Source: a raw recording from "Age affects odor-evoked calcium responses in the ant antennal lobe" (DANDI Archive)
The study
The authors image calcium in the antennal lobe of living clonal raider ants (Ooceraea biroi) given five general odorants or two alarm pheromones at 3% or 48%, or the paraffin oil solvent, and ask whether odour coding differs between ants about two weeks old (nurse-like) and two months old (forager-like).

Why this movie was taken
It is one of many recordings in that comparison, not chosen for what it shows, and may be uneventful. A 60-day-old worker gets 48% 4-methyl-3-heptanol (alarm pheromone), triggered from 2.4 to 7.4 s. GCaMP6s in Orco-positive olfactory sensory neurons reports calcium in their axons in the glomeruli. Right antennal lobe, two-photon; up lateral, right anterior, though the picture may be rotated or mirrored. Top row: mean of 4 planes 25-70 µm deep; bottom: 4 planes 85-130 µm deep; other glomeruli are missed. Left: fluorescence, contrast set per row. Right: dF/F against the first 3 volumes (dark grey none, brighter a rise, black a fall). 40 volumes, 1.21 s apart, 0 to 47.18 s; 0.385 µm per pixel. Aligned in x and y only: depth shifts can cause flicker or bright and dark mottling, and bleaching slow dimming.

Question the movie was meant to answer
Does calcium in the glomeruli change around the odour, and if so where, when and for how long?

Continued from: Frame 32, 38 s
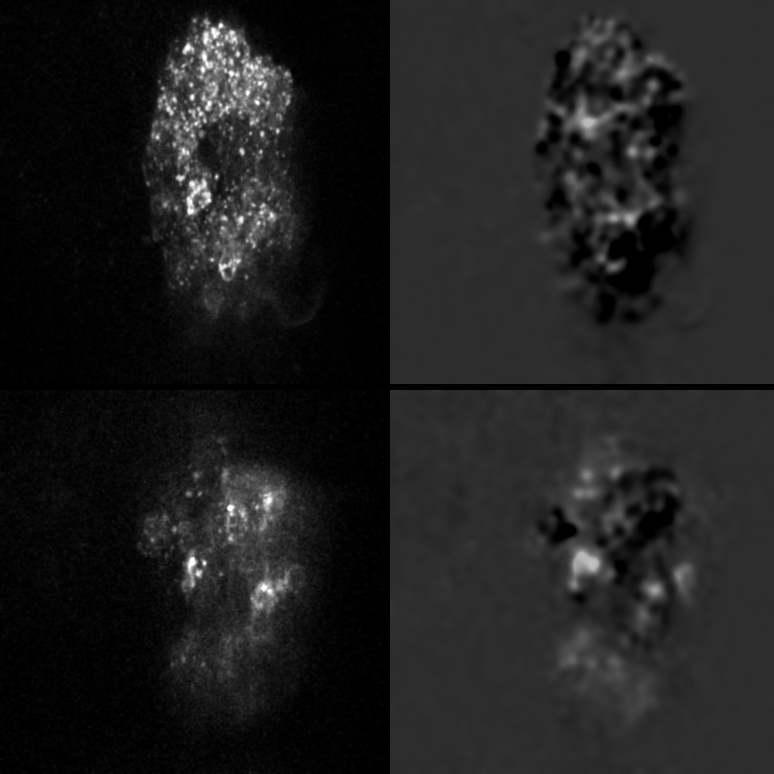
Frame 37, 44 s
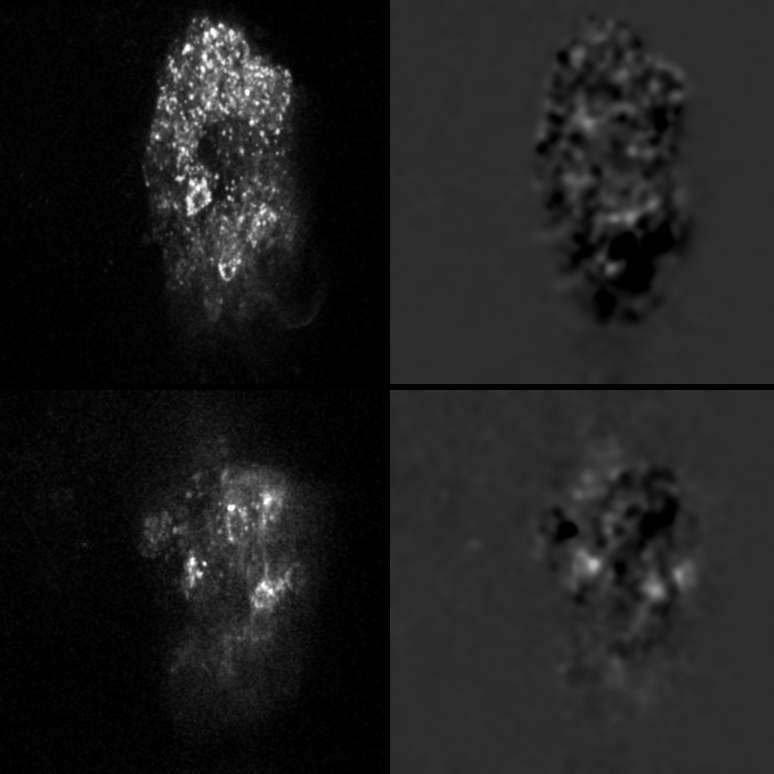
The sensory axons of the deep posterior responder resume losing calcium, yet stay above baseline more than 36 s after the trigger ended. Their dF/F falls most between 38 and 41 s, then levels off, leaving a small moderate core. The anterior glomerulus and its edge spot change little, so the three sites now have similar strength. Receptor neurons feeding the posterior glomerulus are probably firing less as pheromone clears or they adapt, letting clearance outpace entry, while residual firing would maintain the rest.

Part of the posterior fall may be movement, because the lateral deep puncta fade over the same volumes and thin axon-like fibres become clearer in that slab, as if the depth shift suspected at 38 s were partly reversing. The diffuse medial rise drops at 39 s, returns at 40 s and drops again, too erratic for a sustained odour response. The shallow slab stays mottled, with its medial terminals mostly dark.

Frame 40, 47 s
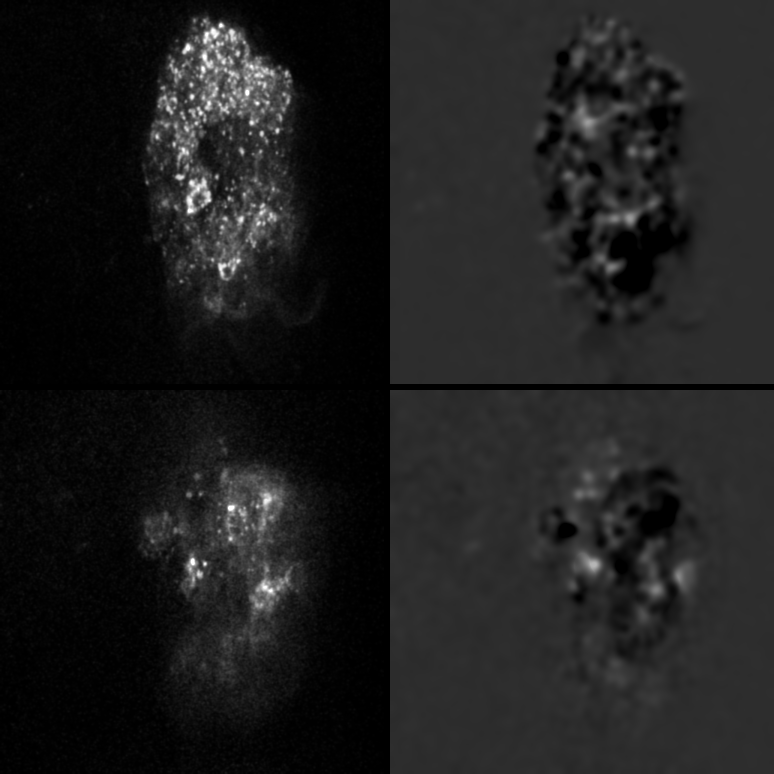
The sensory axons of the deep posterior responder still hold calcium above baseline as the recording ends, almost 40 s after the trigger closed. Only a small core remains; its brightness barely changes from 44 s, while the weaker rise around it shrinks. The fibres at the edge of the anterior glomerulus also stay raised. The anterior glomerulus itself weakens into a patchy remnant by 47 s, but its terminals blur and the thin fibres beside it fade, so tissue shift may exaggerate its loss. Residual receptor-neuron firing, perhaps driven by retained pheromone, probably sustains this tail, although accumulated drift could add a false offset.

The two medial shallow glomeruli return toward baseline at 46 s, then darken slightly, and the deep medial haze rises at 45 s and falls again, repeating their earlier instability.

Overall, this movie supports a sparse, long-lasting response in two deep glomeruli: a posterior one that starts within about a second of the trigger, and an anterior one, with the fibres beside it, that follows some 4 s later. It never shows full recovery.

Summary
Orco-positive sensory neurons turn odour binding on the antenna into spikes, which admit calcium at axon terminals in the glomeruli, where GCaMP6s reports it. Before the trigger, most terminals were steady, apart from unstable medial shallow glomeruli. A small posterior glomerulus in the deep slab began rising in the volume that starts about at the trigger, was strong by 6 s, peaked near 21 s at roughly 60% above its pre-odour fluorescence, and declined slowly to about 20% above by 47 s. An anterior deep glomerulus followed from 6–7 s, peaked near 13 s, and was close to baseline by 47 s. Thin fibres at its anterior edge, probably receptor axons serving it, rose at the same time by about 50% and were still raised at the end. All three sites outlasted the pulse. Firing prolonged by lingering pheromone probably contributed. The rest of the lobe showed no convincing sustained excitation: growing mottling, changing glomerular outlines and medial flicker point mainly to depth shifts.

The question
Yes: calcium rises at a few deep sites and stays raised long after the odour. The anterior glomerulus and its edge fibres are the most secure, because a second recording of the same odour in this ant shows both rising from about 7 s, the fibres again appearing only then, and a propionic acid recording from this ant shows neither. The posterior glomerulus gives the strongest signal here, but it did not respond in that second recording, where it was scarcely visible at rest and perhaps out of the imaged depth. Propionic acid did not excite it. No shallow glomerulus shows a reliable response. The posterior onset is known only to within a 1.2 s volume, which leaves time for a prompt odour response. Durations late in the movie stay uncertain because drift accumulates and recovery is incomplete. The solvent control was not examined, so odour specificity is supported but not proven.

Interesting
1. The responding axons stay active long after the pulse. In Drosophila, with residual odour cleared by suction, positive receptor-neuron responses fell rapidly after odour offset and reached baseline within 20 s (PMC5960692), so retained pheromone is a likely cause here, although receptors that keep firing could extend alarm signalling. I am fairly confident of persistence to about 28 s, less so afterwards for the posterior site; in the second recording the anterior sites were still raised at 47 s. Photoionisation measurements of odour at the antenna, with antennal recordings and longer imaging, would separate these.

2. The anterior glomerulus rises about 4 s later than the posterior one, perhaps because its receptor is less sensitive or pheromone reaches it more slowly. Time to peak also varies among glomeruli and odours in projection neurons of the ant Camponotus fellah (PMC2841603). Its late start repeats in this ant, so confidence in the delay is moderate to high; the order relative to the posterior site rests on this recording. Repeated trials at several concentrations, imaged faster and aligned in depth, would test whether it holds.

3. Several terminals end below baseline, including the dim glomerulus lateral to the posterior responder and an anteromedial shallow region that darkens from about 10 s. Drift or bleaching is more likely than presynaptic inhibition: the dim glomerulus also falls during propionic acid, and the shallow region does not darken in the second recording of this odour. A calcium-insensitive fluorophore in the same axons, solvent trials and GABA-receptor blockers would settle it.

